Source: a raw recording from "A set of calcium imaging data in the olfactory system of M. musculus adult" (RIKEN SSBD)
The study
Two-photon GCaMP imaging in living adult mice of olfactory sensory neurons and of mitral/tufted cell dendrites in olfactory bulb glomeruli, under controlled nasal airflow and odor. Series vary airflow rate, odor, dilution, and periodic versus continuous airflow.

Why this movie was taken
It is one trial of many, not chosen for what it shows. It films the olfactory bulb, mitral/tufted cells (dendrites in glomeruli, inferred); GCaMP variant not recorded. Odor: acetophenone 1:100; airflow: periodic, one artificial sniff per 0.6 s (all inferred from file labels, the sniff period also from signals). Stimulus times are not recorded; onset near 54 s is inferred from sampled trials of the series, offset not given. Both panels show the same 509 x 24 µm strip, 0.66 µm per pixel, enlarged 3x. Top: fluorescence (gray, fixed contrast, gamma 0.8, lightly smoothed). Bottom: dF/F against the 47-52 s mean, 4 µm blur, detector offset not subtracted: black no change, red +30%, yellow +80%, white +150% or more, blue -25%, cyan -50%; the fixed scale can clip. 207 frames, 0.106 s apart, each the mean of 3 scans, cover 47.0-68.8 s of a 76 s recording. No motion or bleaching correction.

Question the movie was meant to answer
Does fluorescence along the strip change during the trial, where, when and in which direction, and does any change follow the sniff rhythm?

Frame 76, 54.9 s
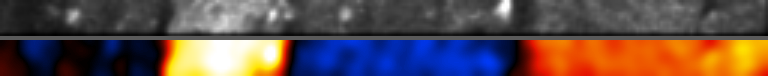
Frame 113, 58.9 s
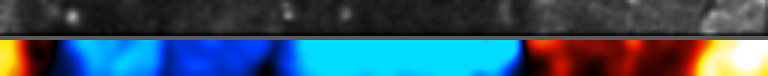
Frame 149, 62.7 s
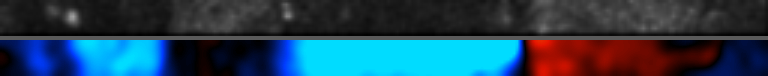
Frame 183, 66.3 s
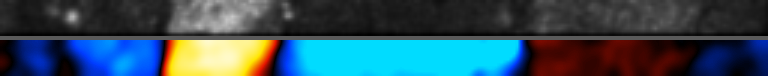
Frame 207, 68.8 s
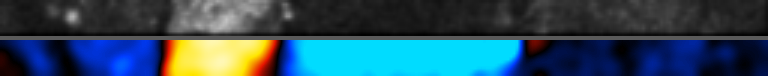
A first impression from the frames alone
Suppression passes the pre-odor trough and outlasts the odor by more than 8 s with no sniff rhythm left. Seen: regular bursts of 35-40% end after one weakened burst on the first odor sniff. Fluorescence reaches about -60% and stays there to the end, although excitation elsewhere stops near 60.3 s and other regions show sniff rhythm again. The notes put the residual swing at about 0.1%. The detector offset is not subtracted, so the real fractional loss may be larger. Inference: spontaneous as well as airflow-driven drive is lost. Persistence after the excited neighbours fall silent argues against inhibition that needs their ongoing firing. Long-lasting presynaptic inhibition, receptor antagonism or inverse agonism by residual odor, or persistently active interneurons remain possible.

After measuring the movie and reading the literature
A sniff-driven glomerulus goes dark after odor
In one trial, a patch of smell-relay nerve endings that brightened with every puff of air gave one weaker, early burst when the odor arrived, faded within about two seconds, and showed no pulse in any of the 13 sniffs measured after the odor response ended.

This rests on one trial and one of six regions. No blank, repeat, receptor imaging or blocker was available, so cause is untested.

Seen: a stretch about 143 um wide, probably one glomerulus, is the strongest airflow follower in the strip, with 12 of 12 pre-odor bursts. The first odor burst is weaker and 124 ms early, against 5 ms jitter. The signal passes the lowest pre-odor trough at 55.25 s and stays below it in 129 of 129 frames. After 60.9 s, 13 of 13 sniff cycles are flat; the rhythm is 0.2% of its former size, within noise. Raw loss is 59%, or 77-88% with background removed. The observation is confirmed.

An optical artefact is unlikely. Drift is under 1 um; two spots outside nearly hold (6 and 15% lower) while two inside go dark. Averaging three scans cannot erase a rhythm that neighbours keep. The excerpt does hide recovery after 68.8 s.

The interpretation is partly supported. Loss of ongoing signal gains support: the pre-odor decay levels at 0.157, far above the 0.064 plateau, though slow calcium decay could mimic this. The argument against inhibition is weak, because region C becomes highly active from 63 s and most of the bulb is unseen. Nor do the neighbours simply recover: B and D return with sniff phases moved by about 180 and 130 degrees, E nearly unchanged, and B is not spill from C.

I favour lost sensory drive at about 50%, split between adaptation or block (27%) and receptor inhibition (23%). Three of six regions, B, C and S, lose most of their rhythm during odor; C returns at about 62.5 s, B from about 64 s, S not at all. The main evidence against adaptation is the order: C, excited most, recovers first, and S, hardly excited, last. Persistent circuit inhibition therefore stays close at 37%.

The nearest paper opened, PMC8059884, already shows suppressed mitral/tufted calcium with reduced glutamate and names adaptation and receptor inhibition. Minutes-long peripheral habituation (PMC4585128) and airflow-driven baseline (PMC13116878) are known. What remains is the complete loss of a strong clean-air rhythm for at least 8 s after odor. I found no report of that, but the source paper could not be read and may plot this trial. It is a clear single instance of a known kind.

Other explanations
1. Persistent circuit inhibition (periglomerular, presynaptic GABA-B/dopamine, lateral), about 37%. For: delayed onset while A, C, D and E are strongly excited; S itself hardly excited. The first reader's argument against it is weak: C is highly active from 63 s, D and E stay rhythmic, and only 24 um is in view. Against: no relief when neighbours fall at 60.3-62.5 s. Needs blockers: not available.
2. Changed airflow or mucosa in the nose, about 8%. For: post-odor phase shifts. Against: D and E pulse on, so any change must be zonal.
3. Cell-intrinsic hyperpolarisation, about 3%. Against: little prior excitation, no decay over 8 s.
4. Focus shift, bleaching, drift, display, averaging or excerpting, about 2%. Each frame averages 3 scans (0.106 s, over 5 frames per sniff), which cannot erase a 0.6-s rhythm, and neighbours retain theirs. The narrow strip is one plane, so axial shift is judged only from spots. The 47-52 s baseline and -50% clip affect the colour panel, not the gray traces. The excerpt ends at 68.8 of 76 s, so it hides whether S recovers, and events before 47 s are unseen.

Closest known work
Nearest: PMC8059884 (passages opened): mitral/tufted glutamate and calcium. Same: suppressive calcium responses, often with glutamate below baseline; adaptation, receptor inhibition or reduced external tufted drive proposed. Differs: suppression scored to 0.5 s after odor. Left as new: complete loss of a strong clean-air rhythm in one glomerulus, lasting at least 8 s after odor.
PMC11908152 (passages opened): acetophenone among odors; suppressed and increasing-then-decreasing glomeruli. Differs: dose, not post-odor persistence.
PMC4585128 (passages opened): 30-s odor lowers later responses for minutes, ascribed to peripheral adaptation. Differs: odor responses, not clean-air rhythm.
PMC7335155 (passages opened): antagonism in OSNs. Differs: mixtures.
PMC13116878 (passages opened): basal activity depends partly on airflow-driven OSN firing. Differs: no such odor-induced silence in passages read.
PMC6597857 (passages opened): reports suppression and incomplete odor clearance. Differs: 0.25 Hz, little clean-air response.
PMC4672005, PMC7378796, PMC3610170 (passages opened): inhibitory responses or sniff locking; no matching silence in passages read.
Patterson et al. 2013: seen only as a reference, not opened; a lead.

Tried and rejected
- Neighbour light as the main source of S's 2% odor-period rhythm: phase matches S, but correlation with D is 0.38-0.75, so some glow is not excluded.
- Focus or drift: spots, registration. Spot 70 fell 6% and spot 288 15% net, so they are not perfectly constant.
- Offset: changes 59% to 77-88%, not the rhythm.
- B as spill from C: rejected; B holds a uniform -68 to -75 deg with amplitude 0.019-0.034 over columns 80-160, while C is near -35 deg.
- Two-exponential fit of S decay: unstable in the centre, not used.
- Pre-odor decay with the level fixed at the plateau: worse (rms 0.0227 vs 0.0175); not decisive.
- Ten searches: no direct report.

